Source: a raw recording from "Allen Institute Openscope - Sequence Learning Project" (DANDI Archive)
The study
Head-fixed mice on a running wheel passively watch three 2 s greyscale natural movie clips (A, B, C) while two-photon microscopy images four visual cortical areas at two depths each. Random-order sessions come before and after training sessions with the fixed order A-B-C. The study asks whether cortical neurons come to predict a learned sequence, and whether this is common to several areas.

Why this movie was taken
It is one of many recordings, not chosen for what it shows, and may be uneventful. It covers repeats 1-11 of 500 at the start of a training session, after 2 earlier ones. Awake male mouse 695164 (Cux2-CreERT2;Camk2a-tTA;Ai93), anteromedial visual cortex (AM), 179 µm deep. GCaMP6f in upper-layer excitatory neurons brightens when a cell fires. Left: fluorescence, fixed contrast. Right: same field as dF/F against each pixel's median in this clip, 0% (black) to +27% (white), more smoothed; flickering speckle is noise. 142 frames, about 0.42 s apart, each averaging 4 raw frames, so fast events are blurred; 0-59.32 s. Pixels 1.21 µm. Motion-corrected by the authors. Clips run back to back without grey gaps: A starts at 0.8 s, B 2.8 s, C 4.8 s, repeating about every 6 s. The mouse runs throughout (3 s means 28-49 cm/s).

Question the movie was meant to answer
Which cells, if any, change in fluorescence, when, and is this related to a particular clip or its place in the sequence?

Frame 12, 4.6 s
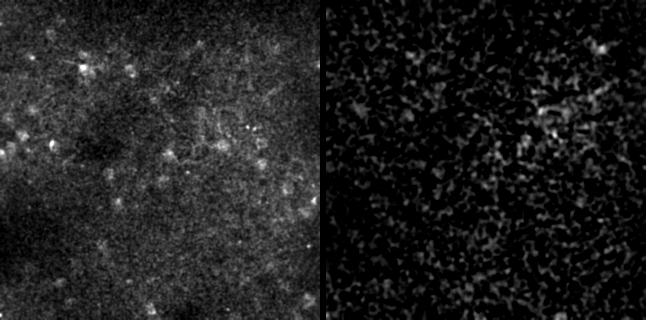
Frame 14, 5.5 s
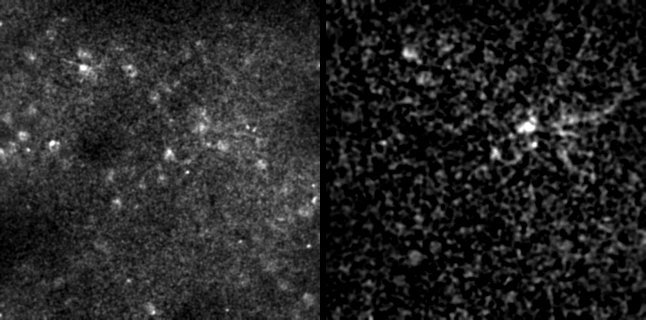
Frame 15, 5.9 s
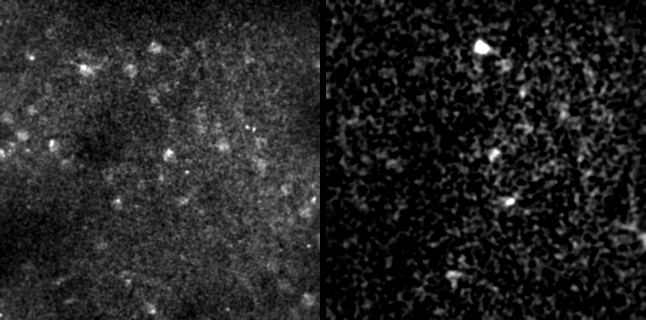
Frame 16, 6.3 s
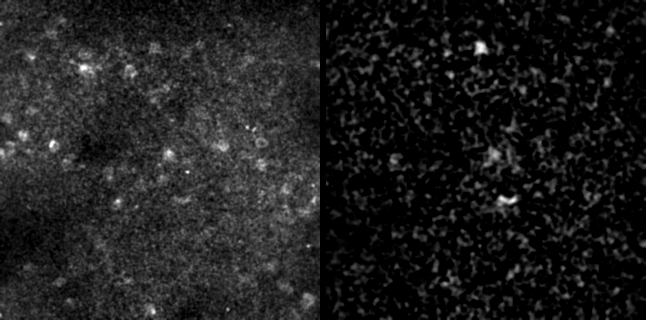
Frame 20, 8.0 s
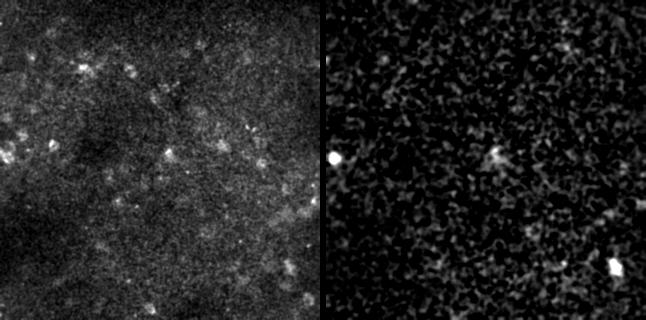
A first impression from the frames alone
A confined neuropil domain lights at one of the three clip cuts, in all ten B-C transitions. Seen: patchy signal spreads over the same region at 4.6, 16.8, 22.7 and 53.0 s, and the notes record it at all ten B-C boundaries. It lasts one or two frames and lacks a single dominant soma. The A-B and C-A cuts do not reliably produce it, so it is not a generic response to a scene change. Established: neuropil GCaMP pools many local axons and dendrites, and AM is retinotopic. Inference: the B-C cut probably makes a local change in the part of the visual field this domain represents. Feedback, or an expectation signal for C, would look the same at this frame rate. The summary's comparison with neighbouring days (no C-locking, mouse mostly at rest) makes gating by running or by order an open question.

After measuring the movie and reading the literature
Branching arbor fires as clip B ends
A branched patch in one mouse's visual cortex, probably mostly one nerve cell's dendrites, lit up at all ten ends of one video clip; next day, in random order, it still favoured that moment (clearly in 3 of 7, including before a blank screen), but on the day before it did so in none of ten.

The patch is real. In this anteromedial field an area about 85 um wide brightens at 10 of 10 B-to-C transitions, by 1.4 to 3.6 % against 0.8 % frame noise. Small rises also precede some A-B cuts.

It is not a smooth cloud. The mean response shows thin branches round a centre, the same in early and late cycles (r 0.57; control -0.01). Branches co-vary away from transitions (0.25; displaced copies' 95th percentile 0.09), but their trial amplitudes barely do (0.12) and the gaps also rise 1.9 %. Mostly one out-of-plane neuron is my inference; no soma was found.

What counts against a simple sensory account comes first. On the previous day none of 10 B ends responded, though an injected quarter-size signal would have been found. Late-B content alone is therefore not enough. That movie was late in a session and mostly at rest, and a pre-training movie was not available, so running, adaptation, focal plane and learning cannot be separated.

What rules against the first reader's cause is timing and order. The signal is already rising in frames labelled 0.4 s before C, and fitted onset is -0.08 s, too early for vision of C. In next-day random order, the six best of 30 transitions are all B ends, led by B-to-grey and B-to-B; 3 of 7 B ends and 0 of 23 others exceed 2.5 SD, and 0 of 7 C starts after other stimuli do. Without the two strongest the difference remains (p 1e-4). The seventh B end is at 0.06, and sizes are a third of the main movie's. In fixed order the end of B and the cut are the same moment, which explains the first reading.

Could processing have made it? Averaging four raw frames blurs timing by 0.42 s and can smear a signal earlier; the fit includes that window, but absolute label convention is uncertain by about 0.2 s, so timing alone is not decisive and random order carries the claim. Registration residue is 0.1 px, with no shift at cuts. The per-pixel median baseline cannot create clip-locked branches. The excerpt is one minute from each session, so 'all ten' covers 10 of 500 repeats. A single plane hides any soma.

This concerns one arbor in one mouse. Short repeatable movie-segment firing is the rule in AM-PM (PMC10619982), and response size drifts over weeks in V1 (PMC8397750). The record reports nothing of this kind. What remains new is one example. A learned prediction of C is possible (about 7 %) but not needed.

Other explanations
1) Response to the B-C cut or to C (first reader): about 5 %. For: coincides in 10 of 10. Against: occurs at B to grey and B to B, not at 7 of 7 C starts after other stimuli, and begins too early. Grey-onset field change elsewhere appears about 0.4 s after the label (other area, offset response, a rough guide only). 2) Learned expectation of C at the end of B, persisting in random order: about 10 %. For: straddles the cut; absent after 1 earlier training day (0 of 10), present after 2 (10 of 10). Against: weaker, not stronger, after 3; the clip B frames explain it without learning. Test needed: pre-training and B-to-other transitions while running; not available. 3) Generic clip-end or scene-change signal: about 2 %; 0 of 23 non-B transitions exceed 2.5 SD in random order. 4) Motion, display, leak or processing: about 2 % (a check and full report). 5) Several cells' processes (a neuropil domain) rather than mostly one cell: about 35 %. For: diffuse 1.9 % in the gaps, weak trial covariation. Against: filaments and off-transition covariation. 6) Gating by running: open. Rest on both other days fits, but 142-day data also differ in session time (repeats 470-480), day and template-field match (0.56 versus 0.83).

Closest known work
Nearest: PMC10619982 (opened, passages read): nearly all LGN, V1 and AM-PM units (97 %) fire in short repeatable movie segments, also in immobile mice. Same: segment-locked firing, including AM. Differs: electrophysiology of units, one 30 s movie, no arbor. PMC8397750 (opened): V1 L2/3 somata have movie episodes fixed in time with gain varying over weeks; fits changing size, but those are V1 somata. PMC5519560 (opened): V1 neuropil patches respond reliably to gratings and correlate over 200 um; ours is confined and filamentous. PMC10849505 (opened): V1 sequence training, activity at an omitted element and predictive bias. PMC8967903 (opened): running lowers mean AM activity but raises reliability. PMC10192216 and PMC10860604 (not opened; abstracts): OpenScope dendrites, different stimuli. Left as new: only one example of an arbor, not a new kind of response.

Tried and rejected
Brain motion; field-wide brightness change; the 5.5 s soma as source; chance template match, by moved or flipped templates, label permutation, half-cycle templates and dropping the two strongest events; insensitivity as the reason for 0 of 10 on the previous day, by injection (somewhat optimistic, because the injected image shares the template's noise and assumes the same focal plane). Other movies gave only a rough bound on absolute frame time. Single-trial random-order maps were too noisy to show filaments by eye. Half-field template correlation there is modest (0.31).

